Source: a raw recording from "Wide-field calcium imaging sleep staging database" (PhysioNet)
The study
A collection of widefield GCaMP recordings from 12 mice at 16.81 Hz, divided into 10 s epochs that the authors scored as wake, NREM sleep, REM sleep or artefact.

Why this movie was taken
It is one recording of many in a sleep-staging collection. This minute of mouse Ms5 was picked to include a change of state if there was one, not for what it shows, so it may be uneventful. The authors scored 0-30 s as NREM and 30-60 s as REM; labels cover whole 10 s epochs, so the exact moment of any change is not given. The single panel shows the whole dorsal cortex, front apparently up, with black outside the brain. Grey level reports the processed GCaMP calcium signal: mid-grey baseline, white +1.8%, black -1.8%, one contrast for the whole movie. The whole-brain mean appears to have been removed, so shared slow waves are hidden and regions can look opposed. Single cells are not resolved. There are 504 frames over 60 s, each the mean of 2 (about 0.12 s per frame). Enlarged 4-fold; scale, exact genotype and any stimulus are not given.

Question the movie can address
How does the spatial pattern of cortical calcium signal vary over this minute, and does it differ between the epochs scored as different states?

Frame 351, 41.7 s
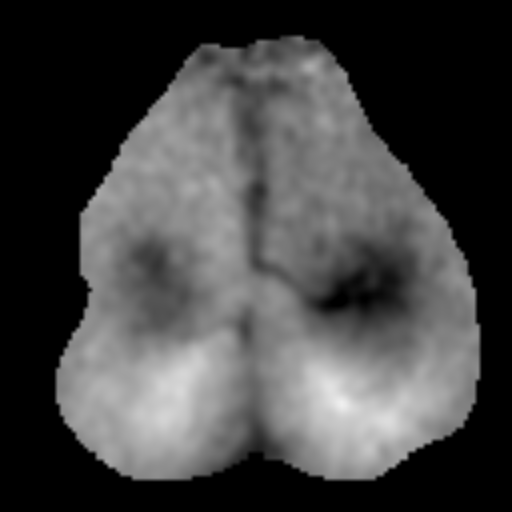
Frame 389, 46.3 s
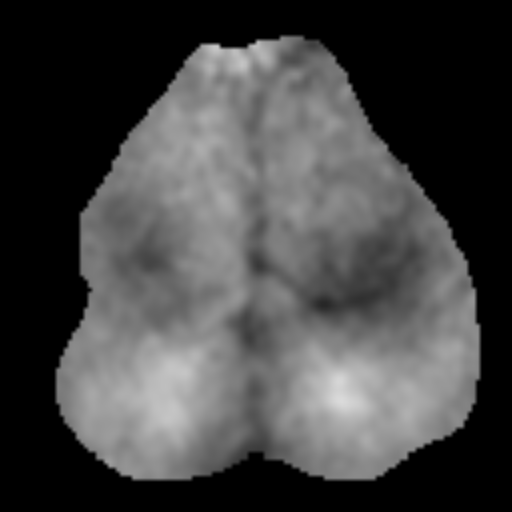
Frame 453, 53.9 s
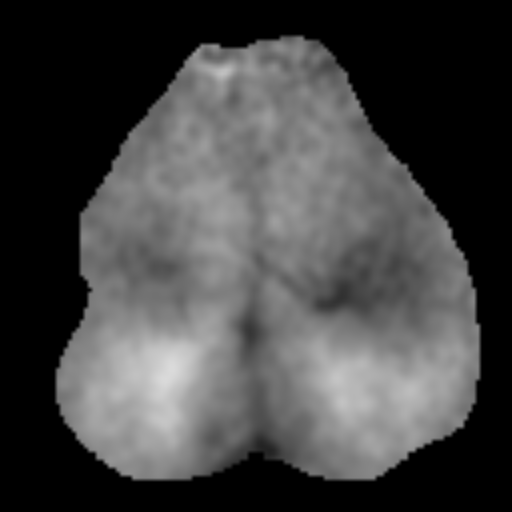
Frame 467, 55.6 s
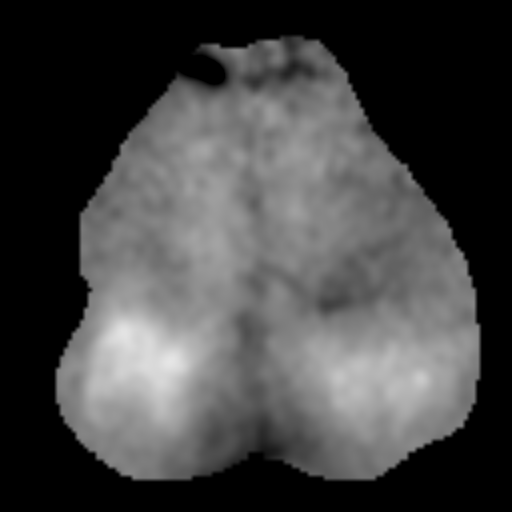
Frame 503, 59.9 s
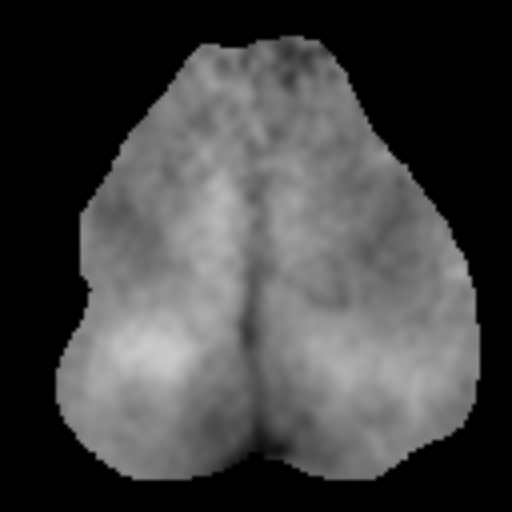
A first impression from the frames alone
Late in REM the former visual core becomes a relative low behind an active anterolateral band. Frames: the posterior pole that reached the display limit at 22-29 s sits at or below the brain-wide average by 55.6-59.9 s. A dark zone spreads from the posterior midline outward from about 47.8-49.5 s, while the active zone moves forward and lateral. Near-neighbouring tissue diverges, which mean subtraction cannot create. Inference: primary visual or retrosplenial cortex may uncouple from higher visual areas as the REM bout goes on. Established knowledge: large sinuses lie at this posterior margin and blood absorbs GCaMP light, so rising sinus blood could darken the pole without any neuronal change.

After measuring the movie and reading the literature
Visual cortex signal fades and shifts in REM
In one REM period of one mouse, the back of the visual cortex faded from well above the cortex-wide average to about that average or below while areas further forward and to the side rose, but none of three other REM recordings showed both changes together and the cause could not be tested.

The cause cannot be tested: there is no reflectance, unprocessed fluorescence, muscle or face record, or spike recording. What follows is a description of one REM bout in one mouse, in signals relative to the removed brain mean.

As scored NREM gives way to REM, posterior cortex is strongly active relative to the rest of the dorsal surface. From about 40 s this fades. The pole cores fall from about +1.6% at 20-25 s to -0.20 (left) and +0.09 (right) at 55-60 s, posteromedial tissue to -0.76 and -1.01, while the anterolateral zone rises to +1.07 and +0.60. The reader's observation is confirmed, except that the fade starts earlier and outward spread is not robust (left lag 0.3-1.6 s, right 2.9-4.3 s, depending on endpoint).

Change comes in two stages. About 60-66% of the core fall and 57% of the left anterolateral rise precede 54 s; the right anterolateral rise occurs wholly in an abrupt step at 54.5-56 s, which also lifts somatosensory cortex and coincides with the largest frame jump in the movie. The two stages have similar maps (r 0.78), which argues against my initial idea of two unrelated events and leaves room for a single shared map scaled over time, neuronal or not. A twitch or brief arousal is only a guess: none of 26 other frame jumps in six movies is followed by this map above r 0.62.

Uncoupling is not supported. Fast core-anterolateral correlation does not fall in this movie, with windows on either side of the 55 s event. Against that, slow signals oppose at 50-60 s (r about -0.4), and fast correlation dips modestly in two of three other REM movies.

Artefacts: a rigid shift explains 4% of the fade and about 20% of the step at an implausible displacement. The fall is smallest near the midline and largest over flanking tissue, against a simple sinus cause. Mean removal means only relative change is known, and regression-type removal could exaggerate local divergence. Blood volume rises from NREM into REM in mice, so residual haemodynamics remain open.

Repeatability is poor: 0 of 5 other movies, 0 of 3 with REM, show the full pattern, with only a partial left-sided anterolateral rise in Ms6_fc2; the late posterior map also matches NREM and wake epochs.

The record has no text and its paper was not found. The nearest opened paper, PMC9653484, reports transient occipital dominance in mouse REM. What is left as new is posterior fading with an anterolateral rise, in one bout.

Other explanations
1. V1/retrosplenial uncoupling from higher visual areas (about 10%). Needs spikes or unprocessed signal (not available). Against: 0.4-3.5 Hz core-AL r does not fall here: L 0.13 (10-30 s), 0.41 (30-40), 0.43 (40-54), 0.45 (56-60); R 0.47, 0.39, 0.45, 0.49; circular-shift 95% limits -0.25 to 0.21 and -0.30 to 0.36, so L 0.13 is at noise and its 'rise' is not firm. For: 0.05-0.4 Hz r is -0.41/-0.42 at 50-60 s (too few cycles, and restates the finding); fast r dips in Ms5_fc6 (L 0.45 to 0.27, R 0.26 to 0.21) and Ms6_fc2 (L 0.53 to 0.39, R 0.66 to 0.62), not in Ms5_fc10 (0.37/0.28 to 0.54/0.55). Core fast sd is 0.043, 0.038, 0.031, 0.035, 0.037, 0.041 by 10 s: no drop in REM.
2. Sinus darkening as sole cause (about 8%). For: midline also darkens. Against: fall is smallest near midline (-0.45, -0.84) and largest over flanking tissue (-1.8 L, -2.2 R); vessel pixels may respond less, so not proof.
3. Diffuse residual haemodynamics as main contributor (about 18%). For: haemoglobin rises NREM to REM, 45 to 75 uM; similar maps at both stages. Against: sub-second-to-seconds step, sharp front. Not excluded.
4. Global-signal processing (about 10% as main cause). Uniform subtraction cannot make neighbours diverge; regression with pixel-specific weights can, so the reader's 'cannot create' is too strong. The 0.78 map similarity fits a scaled fixed map; two components of 57% and 21% fit it less well. Method unrecorded; cannot be tested here.
5. Motion as sole cause (about 4%). Rigid shift explains 4% of the fade and about 20% of the step, needing an implausible 3.3-3.5 px; the same fit gives R2 0.97 on a known 1 px shift. Phase correlation saw 0.3-0.7 px after 40 s.

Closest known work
Nearest opened: PMC9653484 (passages), mouse cortex-wide GCaMP in sleep. Same: occipital (retrosplenial and visual) activity dominates REM, is transient, higher in phasic REM, and often spreads from retrosplenial cortex; global signal removed by regression. Differs: the passages read do not describe posterior fading with an anterolateral rise within a bout; that is all that is left as new, in one bout. Captions of Fig. 4b-c and mention of Supplementary Fig. 13 suggest comparable time courses and spread; figures not seen.
PMC7758068 (opened in passages): blood volume and arteriole diameter rise from NREM into REM; supports the haemodynamic rival, no occipital map.
PMC8615877 (opened in passages): human fMRI, eye-movement-locked V1 activation, modest retrosplenial deactivation in a subset of studies, possibly vascular; other species and time scale.
PMC7469766 (opened in passages): human PET-derived REM networks including striate, extrastriate and retrosplenial regions; no within-bout course.
Lead only, from memory, not opened: Braun et al. 1998, striate-extrastriate dissociation in human REM.

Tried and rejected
Display clipping or duplicated frames: rejected. Rigid image shift: rejected as main cause, with a positive control. Sinus-shaped darkening: fall largest off the midline. Slow outward wave: lag shrinks to 0.3 s L, 2.9 s R with a pre-event endpoint. Loss of fast core-AL coupling: not seen in this movie, small dips in 2 of 3 others. My own first reading, two independent events with the AL gain mostly in the 55 s step: withdrawn, as 57% of the left AL rise came earlier and fade and step maps correlate 0.78. Frame jumps in general evoke this map: 0 of 26 other jumps above r 0.62. REM-specific template: also matches NREM and wake epochs.

